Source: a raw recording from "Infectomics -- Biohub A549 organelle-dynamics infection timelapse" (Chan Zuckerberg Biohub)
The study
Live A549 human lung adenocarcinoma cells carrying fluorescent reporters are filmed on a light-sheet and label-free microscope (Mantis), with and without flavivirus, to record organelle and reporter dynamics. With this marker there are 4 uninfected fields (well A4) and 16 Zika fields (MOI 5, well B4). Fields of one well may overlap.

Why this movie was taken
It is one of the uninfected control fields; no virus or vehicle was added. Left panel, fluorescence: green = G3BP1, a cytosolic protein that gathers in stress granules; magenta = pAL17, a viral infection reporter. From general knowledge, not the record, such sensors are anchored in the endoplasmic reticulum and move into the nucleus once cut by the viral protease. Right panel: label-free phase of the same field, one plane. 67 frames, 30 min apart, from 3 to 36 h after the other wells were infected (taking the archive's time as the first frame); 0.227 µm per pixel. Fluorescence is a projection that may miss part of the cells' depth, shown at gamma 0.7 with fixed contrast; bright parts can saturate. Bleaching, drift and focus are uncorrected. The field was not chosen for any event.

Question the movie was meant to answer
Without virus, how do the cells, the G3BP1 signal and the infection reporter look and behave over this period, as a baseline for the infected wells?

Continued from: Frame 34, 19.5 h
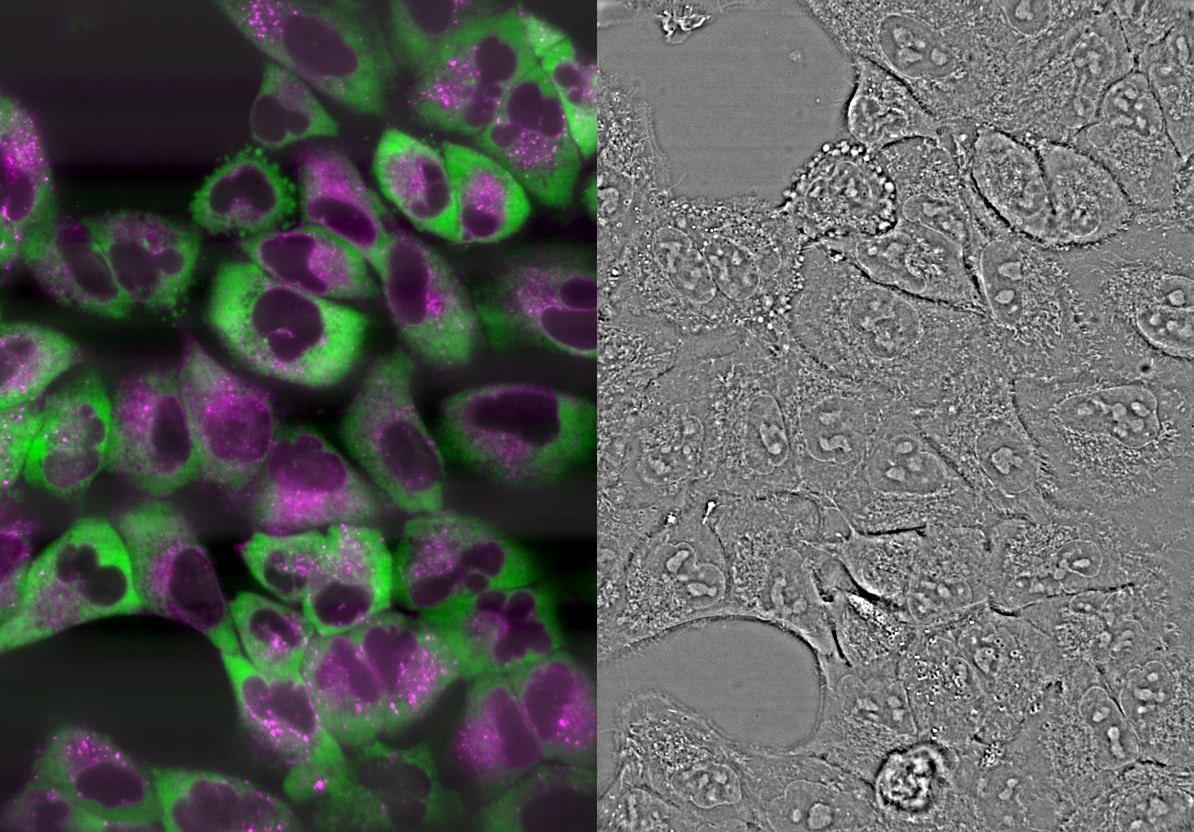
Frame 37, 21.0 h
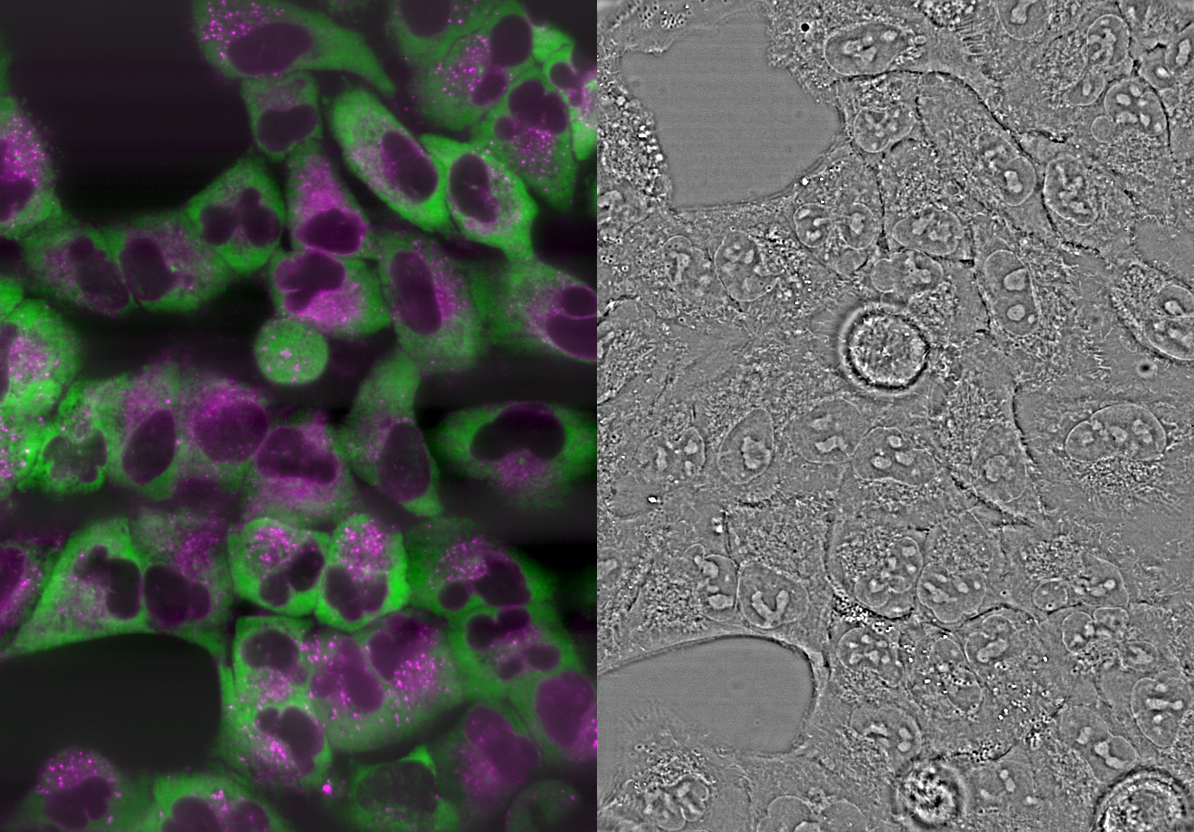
The large bright cell at the sheet's centre has probably entered mitosis. At 19.5–20.0 h a curved pAL17-bearing strand lies in its notched nucleus, fitting a membrane-lined envelope fold. By 20.5 h G3BP1 has entered the nuclear region and the cell is retracting on fibres. At 21.0 h it is a sphere with scattered pAL17 puncta; no chromosome plate is visible yet. Its dimmer G3BP1 may mean only that rounding lifted it beyond the imaged depth. A second cell at the lower-right edge has also rounded by 21.0 h, perhaps for the same reason.

The blebbing sister beside the upper gap recovers: its marginal dots persist at 20.0 h, are largely gone by 20.5 h, and it then spreads smoothly with a lobed nucleus. This supports temporary cortical contraction after division. The bright upper-right daughters elongate while their nuclei become smoother ovals, so post-mitotic lobing can reverse within about 1.5 h. Stress granules and convincing nuclear pAL17 filling remain absent.

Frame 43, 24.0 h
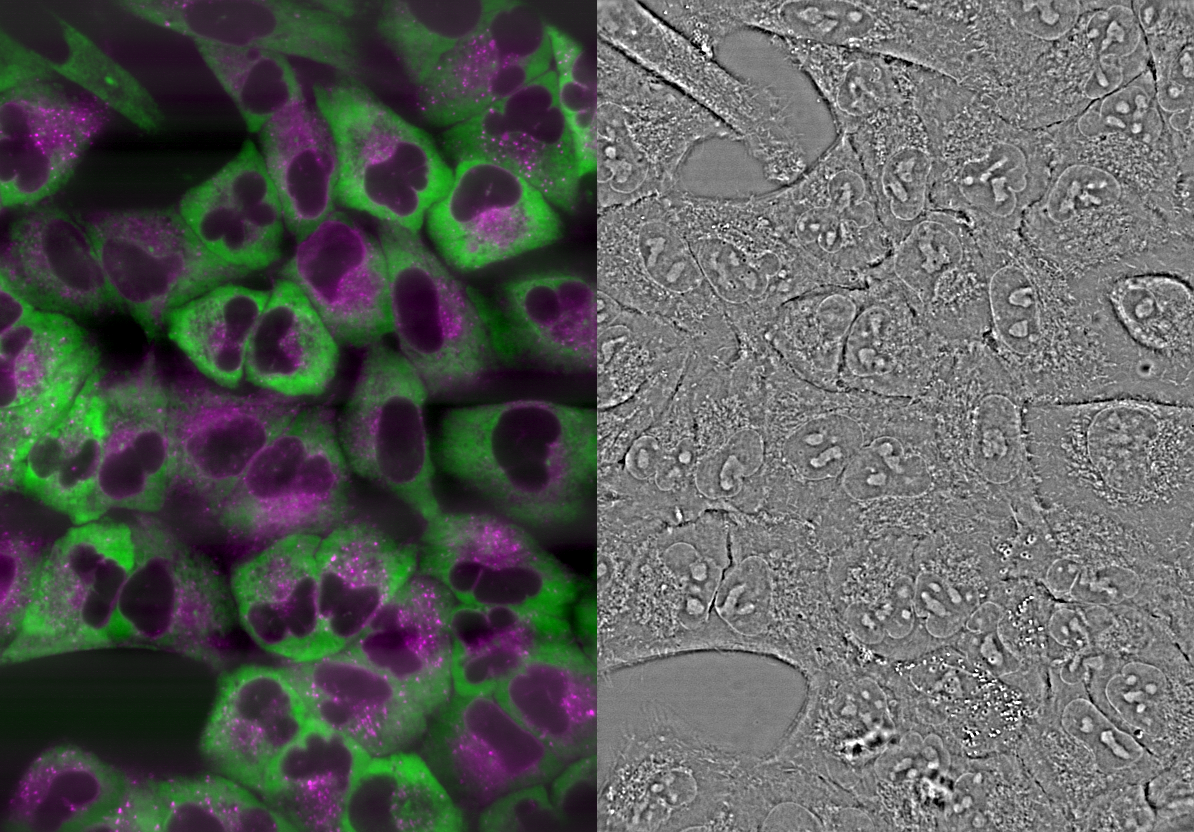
The central sphere was mitotic, and it now yields a pair that re-spreads but stays together. By 21.5 h two rounded daughters already exclude G3BP1 from their nuclei; they flatten by 22.0 h and then keep a broad contact to 24.0 h, unlike the earlier sisters that separated. Their nuclei become lobed after 22.0 h, following envelope reassembly, and their restored G3BP1 brightness supports rounding out of depth as the cause of the earlier dimness. The upper-right daughters' nuclei, smooth at 21.0–21.5 h, are lobed again by 22.5 h without dividing, so their smoothing was temporary. The rounded lower-right cell also splits by 21.5 h.

The upper gap, which has narrowed steadily from about 3,100 µm² at 3.0 h to 1,200 µm² at 21.0 h, is now crossed. A curled, phase-dense edge, probably a ruffling lamella, enters it at 23.5 h, and by 24.0 h a long tapered cell spans it, leaving only about 300 µm² bare and pointing to active migration. A lone G3BP1 spot inside that cell could be a condensate or thick cytoplasm, but is too little to call stress granules.

The corpse shrinks from 22.0 h and a second fragment lies nearby at 24.0 h, suggesting break-up. The cell above the central pair keeps a pAL17-rimmed, hazy nucleus, still favouring membrane signal over cleavage.

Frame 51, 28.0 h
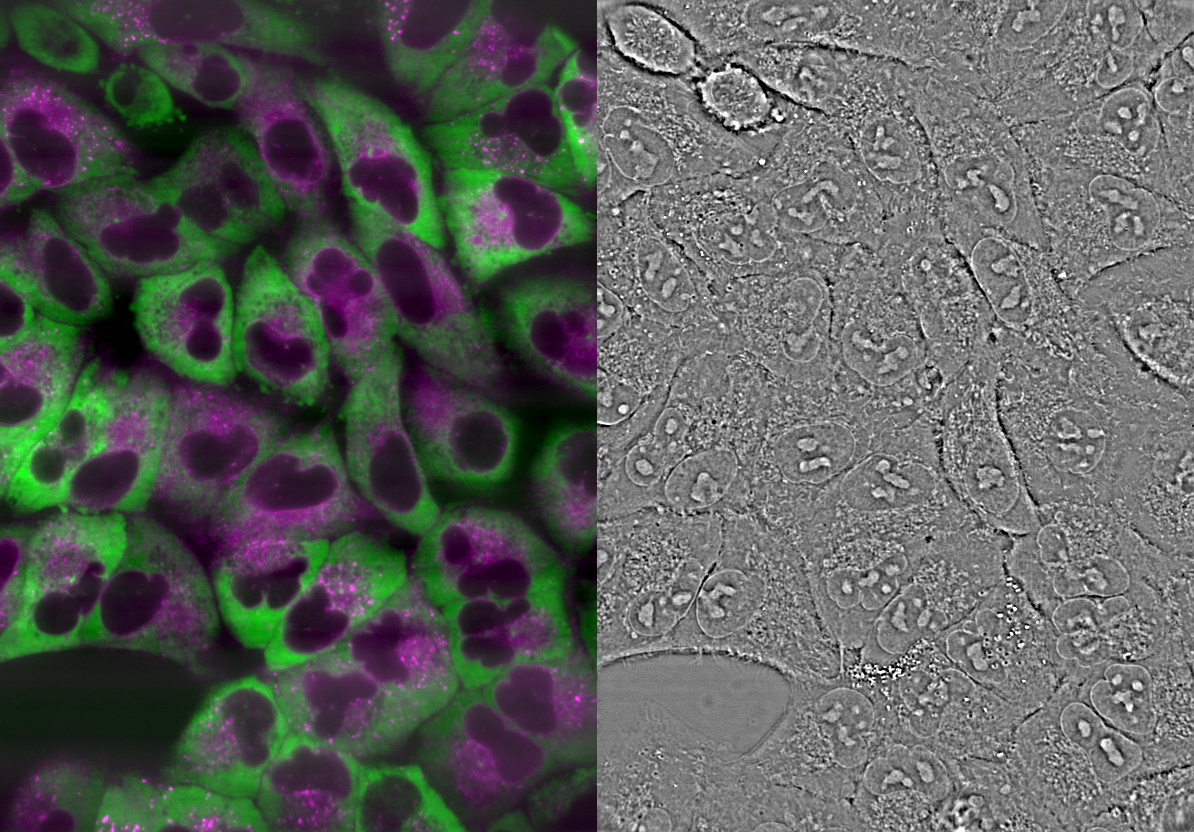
The sheet is closing its upper gap while two more cells divide. The large right-hand cell rounds by 24.5 h, with G3BP1 in its nuclear region around a G3BP1-poor patch, and two nucleated cells lie there by 25.5 h. The tapered cell spanning the gap contracts to a spindle by 26.5 h and a sphere by 27.5 h; by 28.0 h it is a smooth oval and a smaller blebbing daughter. Its G3BP1 spot persists to 26.5 h and is gone by 27.0 h, as G3BP1 enters its nuclear region, so a single stable condensate dissolving at mitosis is possible. Meanwhile neighbours spread into the gap, which is nearly gone by 28.0 h; the lower-left gap barely shrinks.

The central sisters did not stay together as I suggested: a cleft opens by 25.5 h, and they are polarised apart by 28.0 h. Above them, the hazy nucleus loses haze and becomes multilobed without visible division, its pAL17 lying between lobes, again favouring folding and membrane signal over cleavage. The corpse's phase-dense remnant persists at the lower border through 28.0 h, lying over living cells that have neither cleared nor shed it. Stress granules remain absent.

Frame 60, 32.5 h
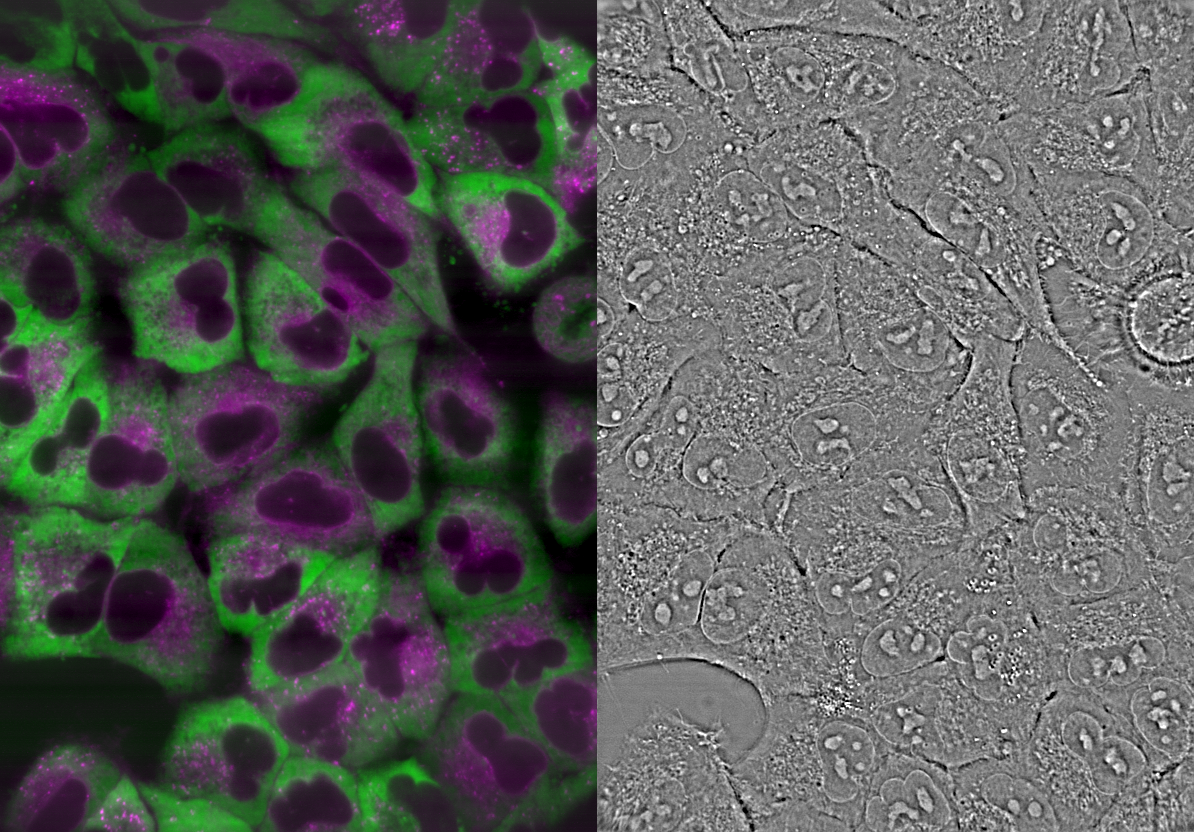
The sheet is closing its last large gap while division becomes sparse. At the upper gap, the blebbing daughter smooths and flattens by 29.0–29.5 h, completing closure. The lower-left gap, almost unchanged over the previous four hours, is now entered from below: a lamella visible in phase from about 30.5 h widens by 32.5 h, and the bare area falls from about 680 to 380 µm² between 28.0 and 32.5 h, with the G3BP1-containing cell body following. This fits actin-driven migration.

The large right-edge cell still has a G3BP1-free nucleus at 31.0 h, indented around a pAL17 cluster. By 32.0 h it has contracted with G3BP1 throughout, and by 32.5 h it is a sphere on radiating retraction fibres, probably in mitosis. It is the only clear new entry, perhaps reflecting crowding or chance in a single field.

Above the central sisters, the multilobed nucleus becomes mainly one oval by 29.5 h without division, so lobing reverses in interphase within about 1.5 h. A small side body persists and could be a lobe or micronucleus; pAL17 lies around it. No convincing stress granules or nuclear pAL17 filling appear.

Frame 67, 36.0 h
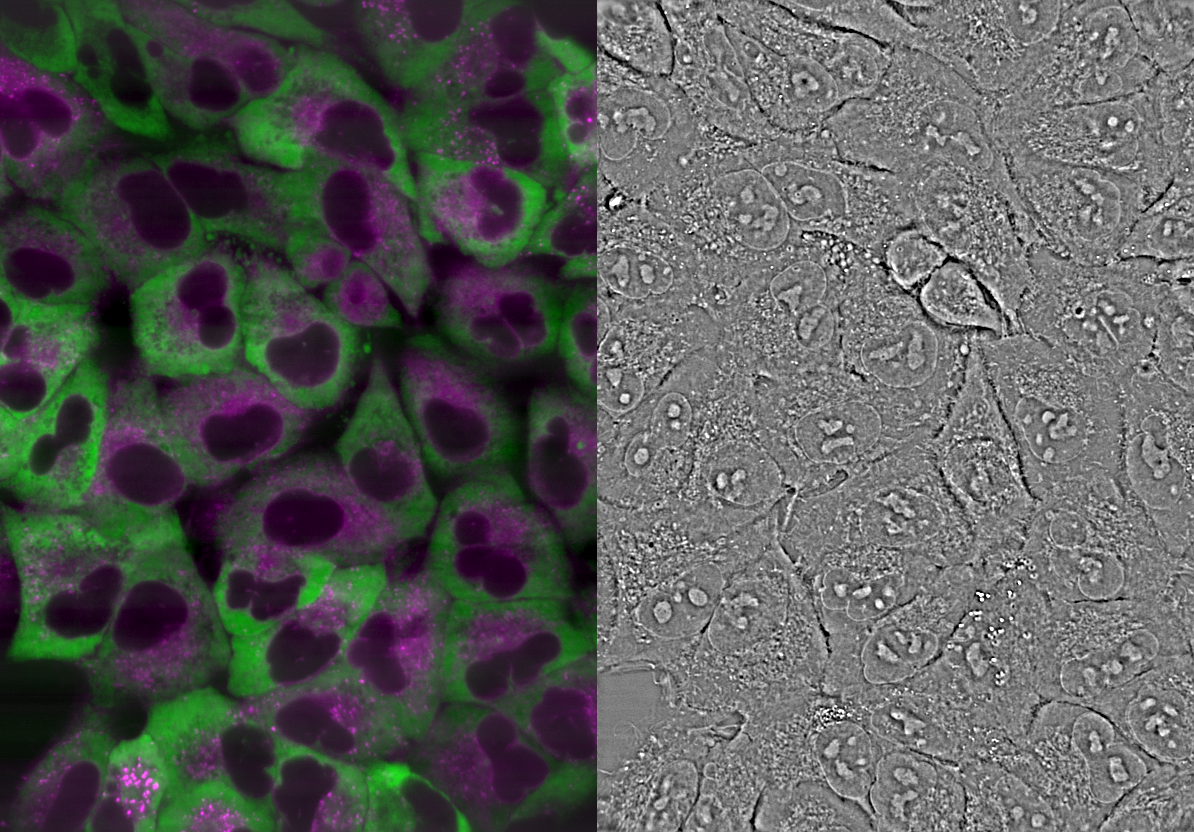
The near-confluent sheet is still dividing and filling its last gap. The right-edge sphere was mitotic: it blebs at 33.5 h, and by 34.0 h flattening cells with G3BP1-free nuclei lie there. The cell with the small nuclear side body is also dividing, so that body did not block mitosis. It is rounded at 35.0 h, blebs at 35.5 h and forms two compact, unequal-looking daughters by 36.0 h, whose pAL17-filled centres could mimic cleavage before nuclei reform. The lower-left gap shrinks mainly after 35.0 h, as G3BP1-rich cells spread in from its lower right.

At the lower border, one cell's bright pAL17 puncta, already present at 33.0 h, crowd into a dense patch at 33.5 h and spread out again as coarse puncta from 34.0 h, perhaps enlarged lysosomes or aggregated reporter. In a central cell, a G3BP1 strand crosses the nucleus at 35.0 h and is gone by 35.5 h, again favouring reversible folding. Most other cells now show pAL17 mainly as a fine mesh and nuclear rim, as expected of the ER.

The control baseline is therefore proliferation, migration, nuclear lobing and variable pAL17 clustering, without convincing stress granules or interphase nuclear filling.

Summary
These uninfected A549 cells form a motile epithelial sheet that grows by division and fills free space by migration. At 3.0 h it is subconfluent; by 36.0 h it is nearly confluent. Its upper gap narrowed steadily and closed by 29.5 h, and its lower-left gap has shrunk to a remnant. Divisions occur from about 5 h, are most frequent between 12 and 19.5 h, and become sparse later. At mitotic entry, G3BP1 invades the nuclear region, sometimes before the cell rounds, and pAL17 puncta scatter. Daughters regather the puncta and exclude G3BP1 from their nuclei, often within 30–60 min, as expected when nuclear envelopes reform. One cell rounded by 9.0 h, never divided, and shrank and blebbed by 14.5 h, probably in apoptosis; its remnant persisted beyond 28 h. Interphase nuclei repeatedly became lobed, and some smoothed again. G3BP1 otherwise stayed diffuse in the cytoplasm. pAL17 combined bright puncta with an ER-like mesh and nuclear rim at first; by 36.0 h the mesh and rim dominated in most cells.

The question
The movie answers the question clearly for this field, but only partly as a general baseline, because it is one of four possibly overlapping control fields. Without virus, the cells proliferate and migrate, with only one clear death (14.5 h). No convincing G3BP1 stress granules appear; marginal dots at 9.5 and 19.5 h fit blebs, and one lone spot (23.5–26.5 h) is too little to count. No interphase nucleus convincingly fills with pAL17: the typical nucleus holds 0.5–0.8 of the surrounding cytoplasmic signal. In one infected field imaged identically, over half of measured nuclei exceed 1.2 from 21 h, and bright G3BP1 spots roughly double to triple by 36 h, whereas here their number (blebs included) shows no rise. The imaging can therefore reveal both responses. Moderate nuclear haze (9.5, 19.5 h), puncta over nuclear folds and mitotic mixing (36.0 h) can still mimic cleavage, so single frames may mislead. Small or brief granules and weak cleavage could escape the projection and the 30 min interval; in other A549 cells with tagged G3BP1, a toxicant's granules peaked at 40 min and took hours to clear (PMC12978184), so comparable ones should have been seen.

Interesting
1. pAL17 puncta fade while the ER-like mesh remains. Punctate signal in the cytoplasm is steady to about 9 h, falls by some 60% by 27 h and then levels off; signal between puncta falls only about a third. The three other control fields follow the same course. Steady bleaching from the first frame does not easily explain a late, selective fall, though it may contribute. Lysosomal turnover, dilution by division or recovery from plating could. One lower-border cell gains coarse puncta instead. Test with ER, Golgi and lysosome markers, and with unexposed control fields.

2. Nuclei become lobed after the envelope has already excluded G3BP1 (15.0–15.5, 16.5–17.0, 22.0–22.5 h), often around the pAL17 cluster. Some smooth within about 1.5 h, after mitosis (19.5–21.0 h) or without division (28.0–29.5 h), but others lobe again (22.5 h) or stay lobed for hours. Microtubule forces, which deform nuclei in lamin-deficient heart cells (PMC12611788), are a plausible cause. I am confident of the timing, less so of mechanism. Test with lamin, chromatin and centrosome reporters while perturbing microtubules or actomyosin.

3. Divisions cluster around 12–19.5 h, then thin as gaps close. The other control fields of this well show rounded and splitting cells through to 36 h without a shared peak, so well-wide synchrony is unlikely; chance, related neighbours or local crowding could explain the cluster. Confidence is low with cells crossing the edges. Test with FUCCI lineage tracking at several seeding densities.

